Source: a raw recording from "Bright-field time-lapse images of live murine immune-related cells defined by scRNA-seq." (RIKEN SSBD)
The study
The depositors filmed single live mouse cells in bright field, then isolated each with an automated cell picker and profiled it by single-cell RNA sequencing, which gave its type. One set covers three cell lines (T cell, leukemia, hematopoietic progenitor); the other covers primary peripheral blood mononuclear cells (CD4+ T, CD8+ T and B cells).

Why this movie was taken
It is one of many recordings in a collection that pairs live label-free images with a sequencing-defined cell type; it was not chosen for any event and may be uneventful. It shows one primary blood B cell. Nikon Ti2-E inverted microscope, 20x objective, transmitted light, one focal plane, a single grey panel. There is no fluorescent marker: brightness is optical contrast and depends on focus. 30 frames, 1 min apart, 0 to 29 min. The field is a 32 x 32 µm crop, enlarged 4x from 100 x 100 px (0.08 µm per pixel as shown), so fine detail is limited. Contrast is fixed; no frames were dropped or averaged. The crop appears to be re-centred on the cell in each frame (inferred), so travel cannot be measured. No treatment, stimulus or control is recorded; medium, temperature and substrate are unknown.

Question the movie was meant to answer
What do the outline, size and internal texture of this B cell look like over 29 min, and do they change?

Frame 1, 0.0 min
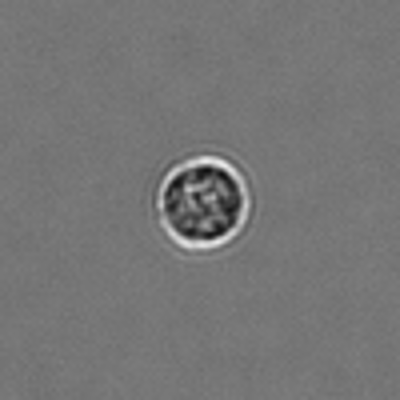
This cell is a primary mouse blood B cell in what looks like a quiescent, unpolarised state: nearly circular, about 6.8 µm across the crest of its bright rim and up to 7.7 µm at the rim's outer edge, with no lamellipodium, uropod or bleb. That size fits a small resting lymphocyte; activated B-cell blasts are typically larger. In resting B cells generally, a nucleus packed with condensed chromatin fills most of the volume, leaving a thin shell of cytoplasm with a few mitochondria. Beneath the membrane, an actin cortex, tethered by ERM proteins (PMC6333714), holds the cell round and supports short microvilli too fine to resolve here. Antigen binding to the B-cell receptor, or chemokine and integrin signals, would loosen that cortex and drive spreading or polarisation, but no stimulus is recorded.

The mottled interior probably reflects chromatin clumps overlaid by organelles; without a label, nucleus and cytoplasm cannot be separated, and the pattern also depends on focus. The smooth, unbroken, refractile edge suggests an intact membrane, though one frame cannot prove viability. The cell has no neighbour in view, so contact cues are absent locally. The recording now asks whether the cortex keeps this shape and volume for 29 minutes, and whether the internal contents rearrange.

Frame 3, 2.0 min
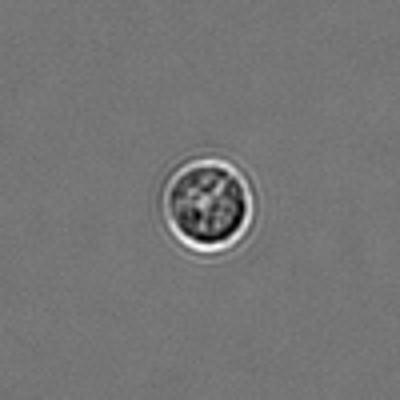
The B cell holds its round shape and its size while the pattern inside it turns over almost completely from one minute to the next. The outline shows no protrusion, bleb or lasting elongation, so cortical tension and cell volume appear balanced, with no sign of spreading or polarisation.

The pale patches inside differ at each minute and cannot be followed individually. In interphase nuclei generally, chromatin domains shift only fractions of a micrometre in a minute, so a true reshuffling of chromatin is unlikely. More probably the weakly attached cell rolls, or its nucleus turns, bringing different chromatin clumps and organelles into the focal plane; mitochondria moving in the thin cytoplasm could add to this. By 2 min a dark crescent lines one side, which could mean that the contents now sit off-centre, but the rim brightens alongside it, so a slight focus or tilt change could also explain it.

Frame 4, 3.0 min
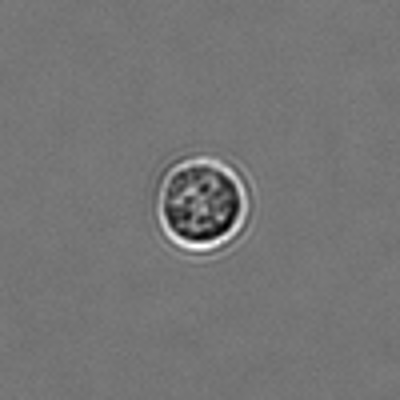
The B cell stays round and about the same size, with no protrusion or bleb, so its cortex still shows no sign of spreading or polarising. A faint flattening of part of the edge is too small to count as a shape change.

The interior changes again, but perhaps less completely than the earlier notes implied: two dark patches, one above the centre and one toward the lower left, have possible counterparts a minute earlier, displaced by roughly half a micrometre or less. If they are the same structures, the cell or its nucleus probably turned or tilted only slightly, while smaller features came in and out of focus. Whether they are chromatin clumps or cytoplasmic organelles cannot be told without a label.

The dark crescent and the brighter rim beside it remain on the same side. A freely rolling cell would tend to carry off-centre contents around with it, so this favours limited rotation, or a fixed optical asymmetry that says nothing about the contents.

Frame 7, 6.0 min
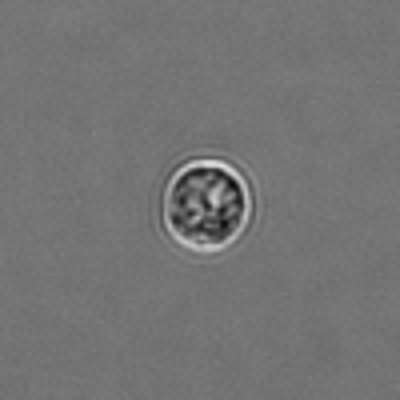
The B cell remains closed and unpolarised, about 6.7 µm across the crest of its bright rim with no protrusion or bleb, so six minutes have passed without sign of spreading. At 6 min it is slightly longer than wide, by roughly 5 to 10% depending on which edge is followed. The cortex may have yielded a little, or an uneven cell may have turned; nothing grows outward.

Inside, its contents keep presenting a new pattern each minute. Elongated pale streaks at 5 min have no clear counterpart a minute later, and the dark patches from 3 min can no longer be followed. The dark crescent spread along more of the edge by 4 min, shifted toward the opposite side by 5 min, and had largely broken up by 6 min. Over the same last minute the lower rim lost about a third of its brightness, leaving the upper rim brighter. The asymmetry can therefore change within minutes and is not a wholly fixed optical effect. Rolling or nuclear turning would fit, but the cell may also have tilted or shifted in focus. Directed organelle transport cannot be inferred from this.

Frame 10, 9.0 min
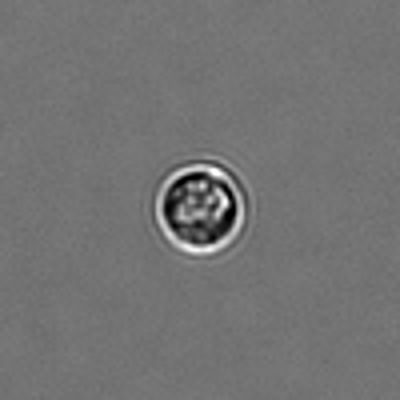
The B cell keeps a rounded cortex, about 6.6 µm across the crest of its rim, with no sustained protrusion or polarisation. Its lower edge looks slightly angular at 8 min but is smooth again a minute later. The cortex may have yielded briefly, but a single frame cannot separate this from a tilt of the cell.

The rim fades nearly all the way round at 7 min and is bright again by 9 min, while the contents show a different pattern each minute. A closed membrane would not lose and regain its whole edge like this, so focus or tilt is probably changing. By 9 min, bright patches cluster inside a dark band that follows most of the cell's edge, with a bright arc on one side. This could be the nucleus and organelles seen within a thin peripheral layer, but contrast rose by about half throughout the cell, so a focus change probably contributes. The near-complete band weakens the earlier suggestion that the dark crescent marked off-centre contents. A bright spot on the rim, new at 9 min, could be a small membrane fold, a refractile granule beneath it or a focus effect; it must persist before it counts as a membrane change.

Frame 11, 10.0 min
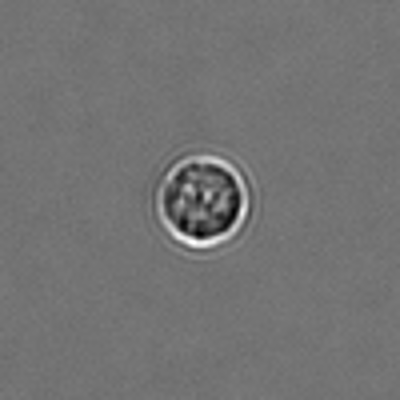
The B cell stays round and unpolarised, and the bright spot on its rim has gone within a minute, failing the persistence test set in the last note. It therefore gives no evidence of a lasting membrane fold or bleb. A granule or brief ruffle could have turned out of view, but a passing focus effect fits equally well.

Inside, the bright arc has disappeared and the dark peripheral band has broken up on one side, so that band is unlikely to mark a stable layer of cytoplasm around the nucleus. Contrast fell throughout the cell, which suggests that a tilt or focus shift contributed, perhaps along with rolling or nuclear turning.

The outer rim looks a few percent wider, but that is about one original pixel, too little to call swelling. The lower edge is again faintly angular, as at 8 min. The cortex may be yielding slightly and recovering, but no protrusion grows from it.

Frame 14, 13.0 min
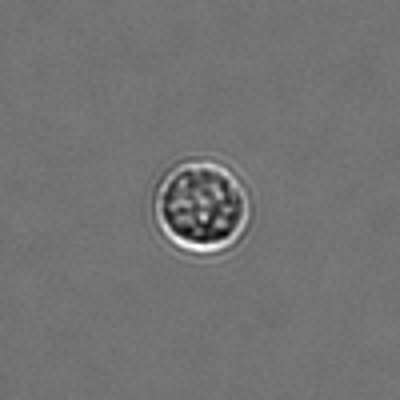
The B cell's cortex yields slightly at its upper edge but stays closed and round, so the cell remains about 7 µm across and unpolarised. At 11 min the upper-right rim blurs and looks notched; a minute later it is continuous, and at 13 min that side is slightly flattened with a thinner rim. A small membrane fold or ruffle, flexing over the actin cortex, could do this, as could local defocus. Nothing grows outward, so this is not a bleb or the start of spreading.

Inside, the pale patches again change each minute. A bright patch left of centre at 11 min has a possible counterpart at 12 min, but it lies nearly 1 µm away and the surrounding pattern matches no better than between unrelated moments, so it is not safe to treat it as one moving structure. Meanwhile the dark band and brightest rim stay along the lower edge throughout. If the whole cell rolled freely, an asymmetry belonging to its contents should move too, so part of it may be optical or due to steady tilt. Nuclear turning or organelle movement inside a nearly stationary cell therefore remains possible.

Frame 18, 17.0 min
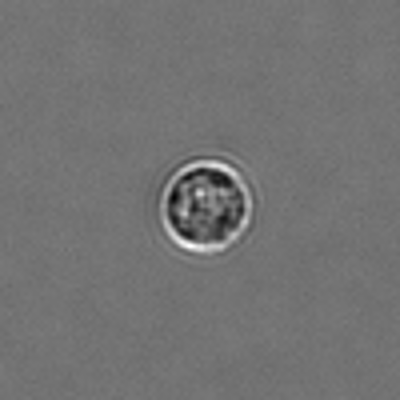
The B cell's contents turn together between 13 and 14 min: the mottled pattern reappears rotated by about 25 to 30° anticlockwise, with at least four pale patches keeping their relative positions. This is a body turning, either the nucleus with its chromatin or the whole cell, and not organelles moving independently. The bright lower rim does not travel round with the pattern, so either the nucleus turned inside a nearly still cell, or that asymmetry is optical or set by how the cell sits. From 14 to 17 min the pattern is replaced each minute and no match is closer than between unrelated moments. Turning out of the focal plane would do this, though focus change could too.

The cortex shows no growing protrusion or polarisation. The edge flattened at 13 min is rounder at 14 min, although its upper-right rim stays thin. The rim then loses about half its brightness at 15 min, most at the upper left, where it almost vanishes, and recovers nearly evenly by 17 min. A tilt or focus change explains this more simply than a membrane change. At 16 min the cell is longer than wide by roughly 6 to 12%, and nearly circular a minute later, so the cortex may also have flexed and rebounded.

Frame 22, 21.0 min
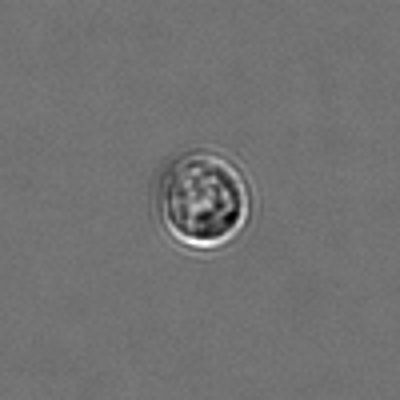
The B cell's contents probably turn as a body again between 18 and 19 min, by about 27° anticlockwise, the same sense as between 13 and 14 min. Several pale patches and a dark patch below centre keep their relative positions through the turn, though the match is weaker than the first. Nuclear turning or a turn of the whole cell could do this. The bright patch above and left of centre belongs to this turning pattern; for 17 to 18 and 19 to 20 min the surrounding pattern no longer matches, so the patch cannot be followed across them safely. From 18 min the darkest contents lie mainly along the lower or lower right edge.

The cell still shows no growing protrusion or sustained polarisation, though its outline varies. It is longer than wide by roughly 7 to 11% at 18 min, closer to circular at 19 and 20 min, then elongated again by 7 to 9% at 21 min. An elastic cortex under tension could rebound in this way, as could an uneven cell turning. The upper-left rim, already weaker than the rest from 18 to 20 min, fades to background by 21 min, as local tilt or defocus would cause, which makes the latest elongation harder to trust. Nothing extends there, so this is not a bleb.

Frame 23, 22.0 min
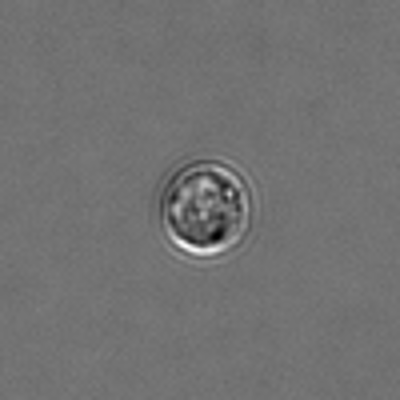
The B cell's outline can be traced past its upper-left side at 22 min as a thin grey line, but the bright rim there has not come back: it stays at background brightness while the lower rim is strong. The line shows a closed edge and no bleb, so the fading reflects local tilt or defocus, or a thinner margin, more plausibly than a membrane gap. The cell remains slightly longer than wide, by less than 10%, and the change since 21 min is within about one original pixel. Its cortex may therefore be holding a mild asymmetry, but shows no protrusion or polarisation.

Inside, the pattern changes again. The darkest patch now lies nearer the bottom of the cell, about 1.5 µm along the edge if it is the same structure. A compact bright spot with a dark surround appears beneath the upper-right cortex; its nearest candidate a minute earlier would have moved the opposite way. If both matches hold, simple in-plane rotation cannot explain them, leaving out-of-plane rolling, nuclear turning or independent organelle movement. The spot could be a refractile granule or vesicle, or a focus effect, and needs to persist to count.

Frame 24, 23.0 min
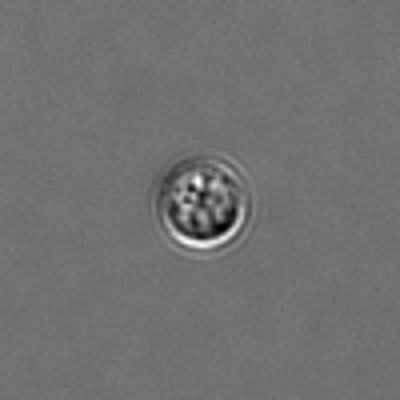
The B cell keeps its closed, rounded outline and roughly 7 µm size, while its upper-left edge becomes a broad, dim margin. The bright rim on this side has been at background level since 21 min; what changes now is that the thin line seen a minute ago gives way to a wider band. A cell rocking on a weak attachment could do this by tilting that side out of focus, as could a shallow membrane ruffle or a continuing focus change. The margin stays within the cell's rounded outline, so this is not a bleb or spreading.

Inside, the compact bright spot beneath the upper-right cortex is gone, failing the persistence test. The brightest patch, left of the top, is over 2 µm from that spot, but lies within half a micrometre of a fainter pale patch seen at 22 min, so it may be that patch brightening. The darkest patch probably persists, about half a micrometre back along the lower right edge. Contrast rose throughout the interior and along the lower rim, so a tilt or focus change probably contributes, alongside possible nuclear turning or organelle movement.

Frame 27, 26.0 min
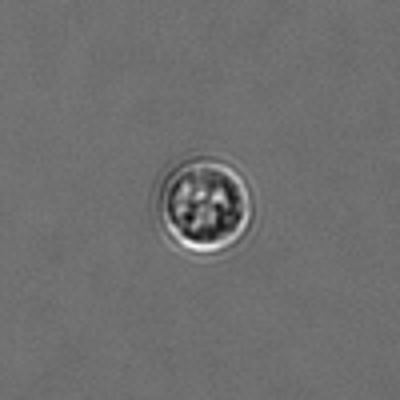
The B cell partly regains its outline by 26 min: the dim upper-left margin is present at 24 min, narrows with a faint rim at 25 min, and is replaced by a thin edge a minute later. The recovery is incomplete, since the upper-left rim is still close to background brightness while the lower rim stays strong. The cortex again ends the interval rounded and unpolarised. A slow return over two minutes fits a weakly attached cell rocking back, or a shallow ruffle settling, though slow focus change could look the same. At 25 min the lower right edge is straighter, then rounds up within a minute. The cortex may have flexed, but nothing extends from it.

Inside, a very dark patch probably stays near the lower right throughout, shifting by about half a micrometre per minute to 25 min; at 26 min a dark patch still lies within about 0.2 µm of that place, although one at lower left is now slightly darker. The pale patches around it change every minute. Dark contents have often lain in this part of the cell, so a recurring tilt or focus effect could mimic one lasting structure. Tilting, nuclear turning and organelle movement all remain possible.

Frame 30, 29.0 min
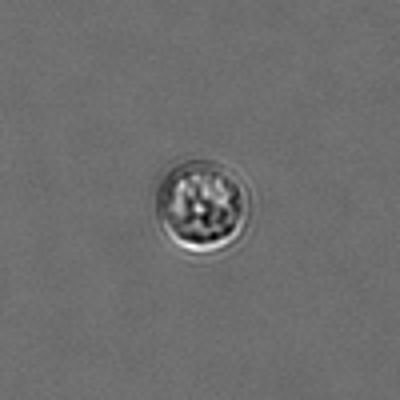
The B cell ends the recording rounded and unpolarised, with no growing protrusion or bleb, so it shows no sign of activation-type spreading. Its right edge looks angular at 27 min, when the cell is slightly elongated, but is smoother a minute later, consistent with a cortex that flexes and rebounds. Its outer edge now measures about 5% smaller than in the first minutes, but through the movie this apparent size falls and recovers with rim brightness, so focus or tilt probably explains most of it; a slight volume loss cannot be excluded.

The upper-left rim drops back to background from 27 min, and by 29 min a dim margin up to about 1 µm wide lies there, within the rounded outline. That rim has stayed near background since 21 min and weakened over the recording as a whole, so slow focus drift or a growing tilt fits the trend, with rocking on a weak attachment, a shallow ruffle or organelle-poor cytoplasm as possible causes of the minute-to-minute changes.

Dark contents stay mainly along the lower edge, while the pale patches keep changing. Bright spots at 27, 28 and 29 min are over 1 µm apart, too far to match confidently. Nuclear turning, organelle movement and tilt remain unseparated.

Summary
This primary B cell behaves like a small resting lymphocyte: it stays rounded from 0 to 29 min, about 6.5 to 6.8 µm across the crest of its rim in most frames. In resting lymphocytes generally, an actin cortex tethered to the membrane keeps the cell round around a large nucleus, while ion pumps and channels maintain its volume. Here, no lasting protrusion, bleb or polarisation appears, so there is no sign of activation-type spreading. A CD8+ T cell filmed on the same plate number crawls with a long protrusion and then rounds up, so such activity would have been visible.

The contents change pattern so fast that neighbouring minutes are, on average, no more alike than distant ones. The clear exception is 13 to 14 min, when the whole pattern turns about 25 to 30° anticlockwise; 18 to 19 min probably shows a similar turn. The contents therefore move as a body at least once, as a turning nucleus or cell would.

The cell is slightly longer than wide, most at 6, 16, 18, 21 to 22 and 27 min, by roughly 5 to 10%. The rim is nearly even at 0 and 6 min. It fades all round at 15 min, recovers by 17 min, and from 21 min stays at or near background on the upper left, with only partial returns of a thin edge at 22 and 26 min. Tilt, slow focus drift and a shallow ruffle all remain possible.

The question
The movie answers this partly. Outline is answered well: a closed, nearly circular body with small, mostly brief departures. Size is answered less well. The outer edge appears about 5% smaller in the last minutes than in the first, but apparent size falls and recovers with rim brightness, so this is probably mostly optical. Changes below about 0.3 µm, one original pixel, cannot be judged, and volume is only inferred from one plane.

The internal texture is mottled and clearly changes. In-plane turning accounts for one interval securely and one probably; for the rest, one unlabelled focal plane at one frame per minute cannot separate turning out of plane, organelle movement, tilt and focus. Viability and response to stimuli are not tested.

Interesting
1. The contents turn together by about a quarter of a radian between 13 and 14 min, or a little more, while the bright lower rim stays where it is, and probably turn again the same way from 18 to 19 min. The nucleus may turn inside a quiet cortex, or a weakly attached cell may roll, which would also explain why the pattern is usually lost within a minute. I am confident of the first turn, less of the second, and not of what turned. Label DNA, membrane and mitochondria, take z-stacks every few seconds, and compare ATP-depleted and fixed cells.

2. The upper-left rim weakens over the recording and stays lost from 21 min, while dark contents often lie opposite. The cell may be settling and tilting on a weak contact, focus may be drifting, or a mild internal polarity may be developing. Confidence in the fading is high, in polarity low. A membrane and centrosome label with z-stacks, plus a fixed bead as a tilt and focus control, would separate these.

3. The outline is repeatedly elongated by 5 to 10% along much the same direction, and usually rounds up within a minute or two. This could be cortical tension restoring shape, or an uneven cell turning. Confidence is low to moderate. Higher-magnification 3D membrane imaging, with and without myosin or actin inhibitors, would test it.

